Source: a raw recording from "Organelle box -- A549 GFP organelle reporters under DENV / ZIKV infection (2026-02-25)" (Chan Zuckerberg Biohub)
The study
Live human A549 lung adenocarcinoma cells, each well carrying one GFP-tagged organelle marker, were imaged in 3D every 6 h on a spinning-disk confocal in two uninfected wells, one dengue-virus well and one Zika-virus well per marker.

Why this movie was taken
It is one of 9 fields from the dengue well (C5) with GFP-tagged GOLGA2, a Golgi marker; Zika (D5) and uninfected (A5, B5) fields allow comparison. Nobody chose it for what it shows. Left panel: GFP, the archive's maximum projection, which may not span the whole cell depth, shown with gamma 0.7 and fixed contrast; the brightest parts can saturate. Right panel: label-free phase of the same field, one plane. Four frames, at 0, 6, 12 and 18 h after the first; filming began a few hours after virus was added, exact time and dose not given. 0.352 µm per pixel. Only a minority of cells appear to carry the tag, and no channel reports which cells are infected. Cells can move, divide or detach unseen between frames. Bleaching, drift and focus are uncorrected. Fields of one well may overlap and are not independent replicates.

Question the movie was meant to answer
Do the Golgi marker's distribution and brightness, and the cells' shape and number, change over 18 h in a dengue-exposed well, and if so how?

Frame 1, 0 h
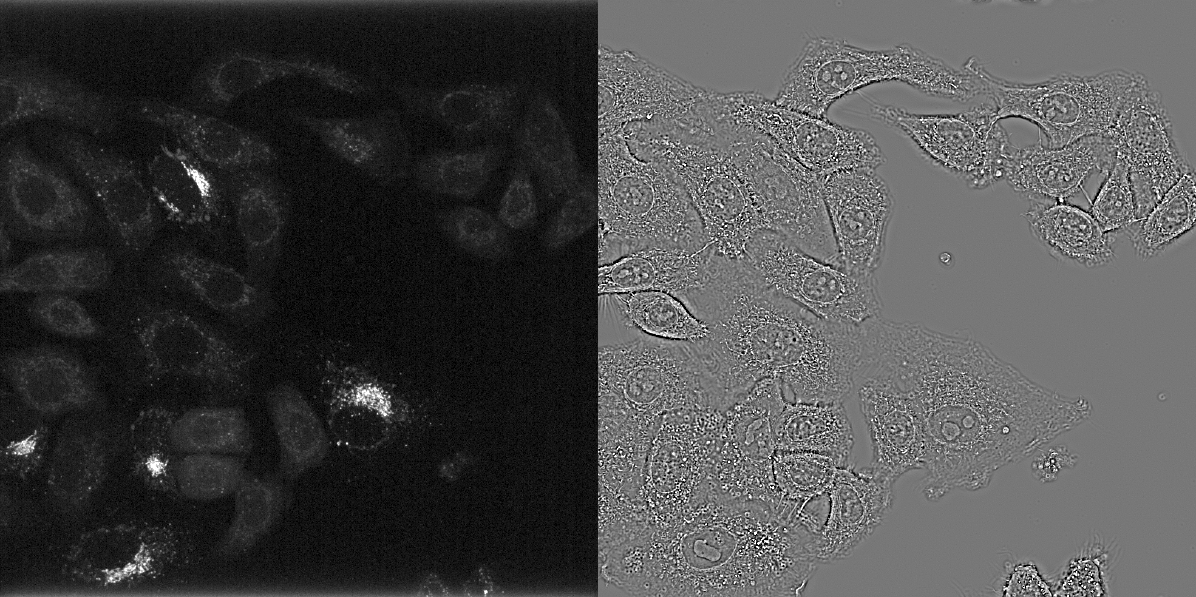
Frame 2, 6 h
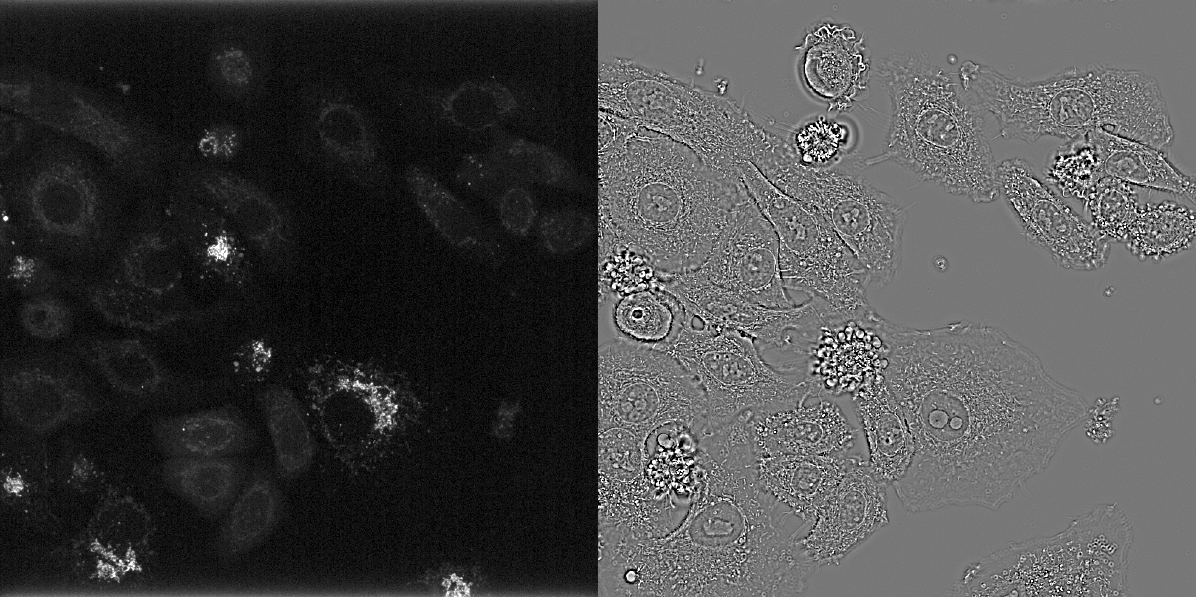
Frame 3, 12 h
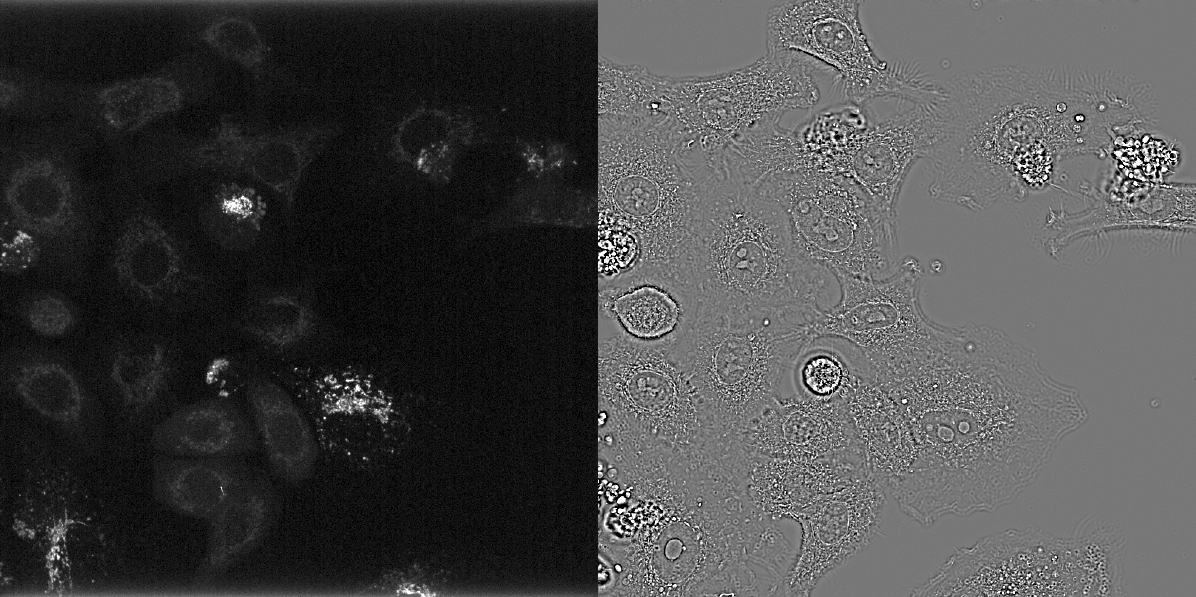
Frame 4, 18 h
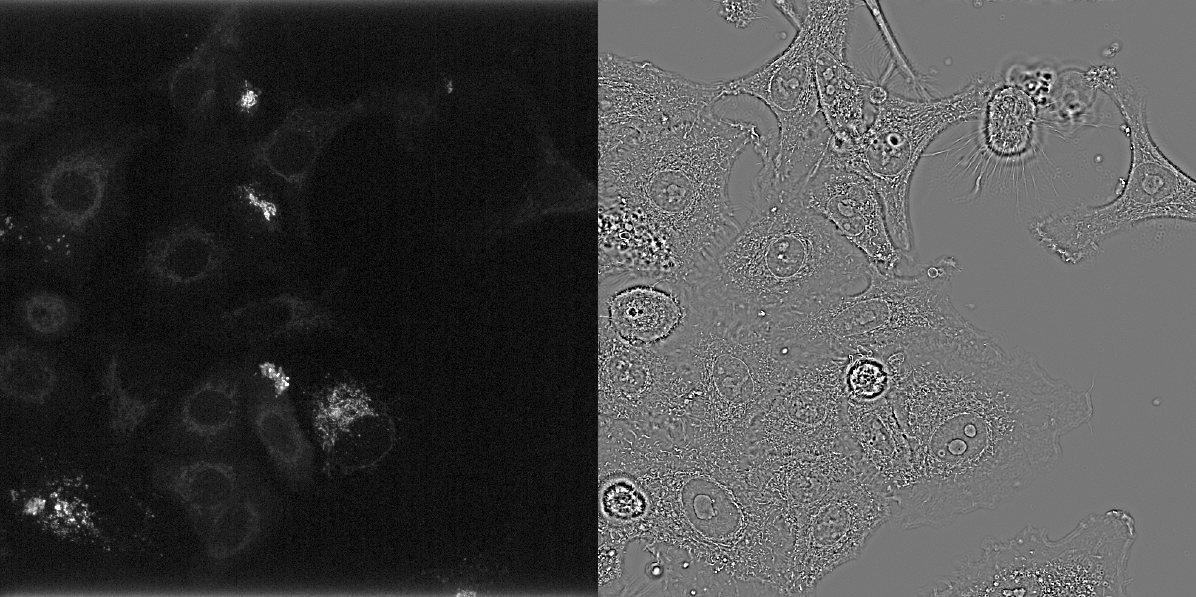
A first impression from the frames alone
Golgi regathers while its texture stays fragmented and its signal drops. Seen: the GOLGA2 cap loosens to an arc (6 h), breaks into coarse clumps plus outlying puncta (12 h), then returns to one juxtanuclear patch (18 h) that is finer grained, with about half the earlier signal (notes). Established: dynein-driven gathering and GRASP/golgin-dependent ribbon linking are separable in other cells. Inference: positioning may have recovered while linking did not, or the outlying pieces were lost or turned over rather than returned. Focus, bleaching or stacking in depth could also lower the signal.

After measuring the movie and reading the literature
A dengue-well Golgi loosens, then regathers dimmer
In one large cell of a dengue-exposed well the Golgi spread and became clumpy over 12 hours and was partly gathered again, about a third dimmer, at 18 hours; uninfected cells show milder versions, and whether its pieces stayed unlinked cannot be told from this movie.

The main limits first. This is 1 cell in 1 sequence. The tests for cause (infection label, cell-cycle or microtubule marker), dimming (z-stack) and linking (FRAP) cannot be run on these files.

The cell is recognised in 4 of 4 frames by one large nucleus with two unequal nucleoli and its broad lamella; no division is seen. Its Golgi is a dense cap at 0 h, an arc at 6 h, coarse clumps at 12 h and a single patch at 18 h. Spreading and partial regathering are seen: radius 5.5, 7.6, 7.7, 6.4 µm; area 119, 212, 217, 156 µm². The sum falls 32% against 0 h and 36% against 12 h; only the peak halves.

Whether the texture stays fragmented depends on the measure. Contrast and grain return close to 0 h, and a low threshold gives one piece. Against my reading, adaptive segmentation still finds 14-19 pieces at 18 h versus 3-5 at 0 h, more than in 4 of 4 uninfected cells tracked to 18 h. Outlying puncta show no clear loss.

The projection could have produced part of this. It may not span the cell, and depth changes would alter sum and grain. Gamma and saturation hide the true 0 h peak. Simple blur, noise or clipping do not reproduce the changes.

Uninfected cells show parts of the sequence. One loosens and partly recovers contrast, but its radius does not return; one spreads to a broken ring, then may divide; one stays coarse throughout. None of the 4 tracked to 18 h completes it, and their last-interval changes (-23 to +40%) are milder than -36%. But median signal of bright Golgi objects falls from 12 to 18 h in 5 of 6 fields, 3 of 3 uninfected included, so dimming is not special to dengue, although divisions contribute. Signal also fell in dengue_8 cells (-50% and -22% over 18 h, tracks by position), which I had wrongly called bright; this leaves a viral contribution open.

I favour ordinary ribbon remodelling (about 55%). The nearest paper opened, PMC7290758, describes reversible ribbon extension over the RPE1 cell cycle; what is left as new is one A549 cell regathering without visible division and dimmer. Dengue is known to disperse GM130 in other cells (PMC8648732). Positioning recovering without linking is untested inference (about 10%). The record reports no result and no paper accompanies it.

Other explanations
1. Depth sampling of the projection as the main cause of dimming and finer grain (about 40% for the dimming; overlaps with the favoured reading). For: the projection may miss depth; the patch moved; 18 h is dimmer in 5 of 6 fields. Against: no blur, phase sharpness kept, dim untagged cells nearly unchanged from 12 to 18 h (0.0297 to 0.0281).
2. Bleaching: under 10% as sole cause. Against: 12 h is as bright as 0 h. Two of four uninfected cells kept their signal within 2% in the last interval, one rose, one fell.
3. Dengue-driven Golgi stress with GOLGA2 loss: about 20%. For: dengue disperses GM130 in other cells (PMC8648732); Golgi stress degrades GM130 (PMC6972958). Correction to my first report: dengue_8 cells do dim; two tracked by position go 361 to 180 (-50%, track crosses other cells, debris close at 18 h) and 366 to 285 (-22%). A second tagged cell in the main field fell from 310 to 168 (track uncertain). Against: no infection label; one dengue well; the Golgi regathers; published GM130 dispersal was imaged at 48 h and GOLGA2 mRNA rose.
4. The reader's reading, position restored but linking not: about 10%. For: Otsu objects 14-19 at 18 h, above 4 of 4 uninfected cells. Against: contrast and grain return; one threshold joins everything; continuity of membrane is not resolved.
5. Division with half the signal lost to a daughter: under 3%; same nucleus and nucleoli.

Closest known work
Nearest: PMC7290758 (opened, passages read): RPE1 Golgi goes compact to extended to compact over the cell cycle. Same: reversible spread along the nucleus. Different: uninfected, ends in mitosis, no signal loss in the passages read. Left as new: only that one A549 cell in a dengue well regathered without visible division and dimmer.
PMC8648732 (opened, passages read): dengue and Zika disperse or expand GM130 and raise GOLGA2 mRNA. Different: fixed at 48 h (mRNA at 24 h), other cell lines, no recovery in the passages read.
PMC6972958 (opened, passages read): Golgi stress degrades GM130 by proteasomes and disperses the Golgi, partly in A549. Different: drugs or knockdown; loss goes with dispersal, not regathering.
PMC11873256 (not opened, abstract only): hypoxia degrades GM130 while the Golgi condenses; intestine.
PMC6953117 (not opened, abstract only): Golgi regains compact form after drug stress, involving giantin.

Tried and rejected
Fixed thresholds for fragment number (they follow brightness), so Otsu, CV and autocorrelation were added. Dimming, noise, clipping and blur simulations. Division. Loss of outlying puncta (not supported). Bottom-left tagged cell as a second case: overlaps other bright objects and the frame edge. Upper tagged cell: track uncertain. Dengue_1 spread cell: ends as a compact mass because it rounds and blebs. Withdrawn from my first report: 'dengue_8 stays bright' (a check contradicts it) and 'loosening in 3 of 3 uninfected fields': uninfected1_4 shows a ring before mitosis and a stable coarse Golgi, uninfected2_8 splits into lobes with later fate unclear.

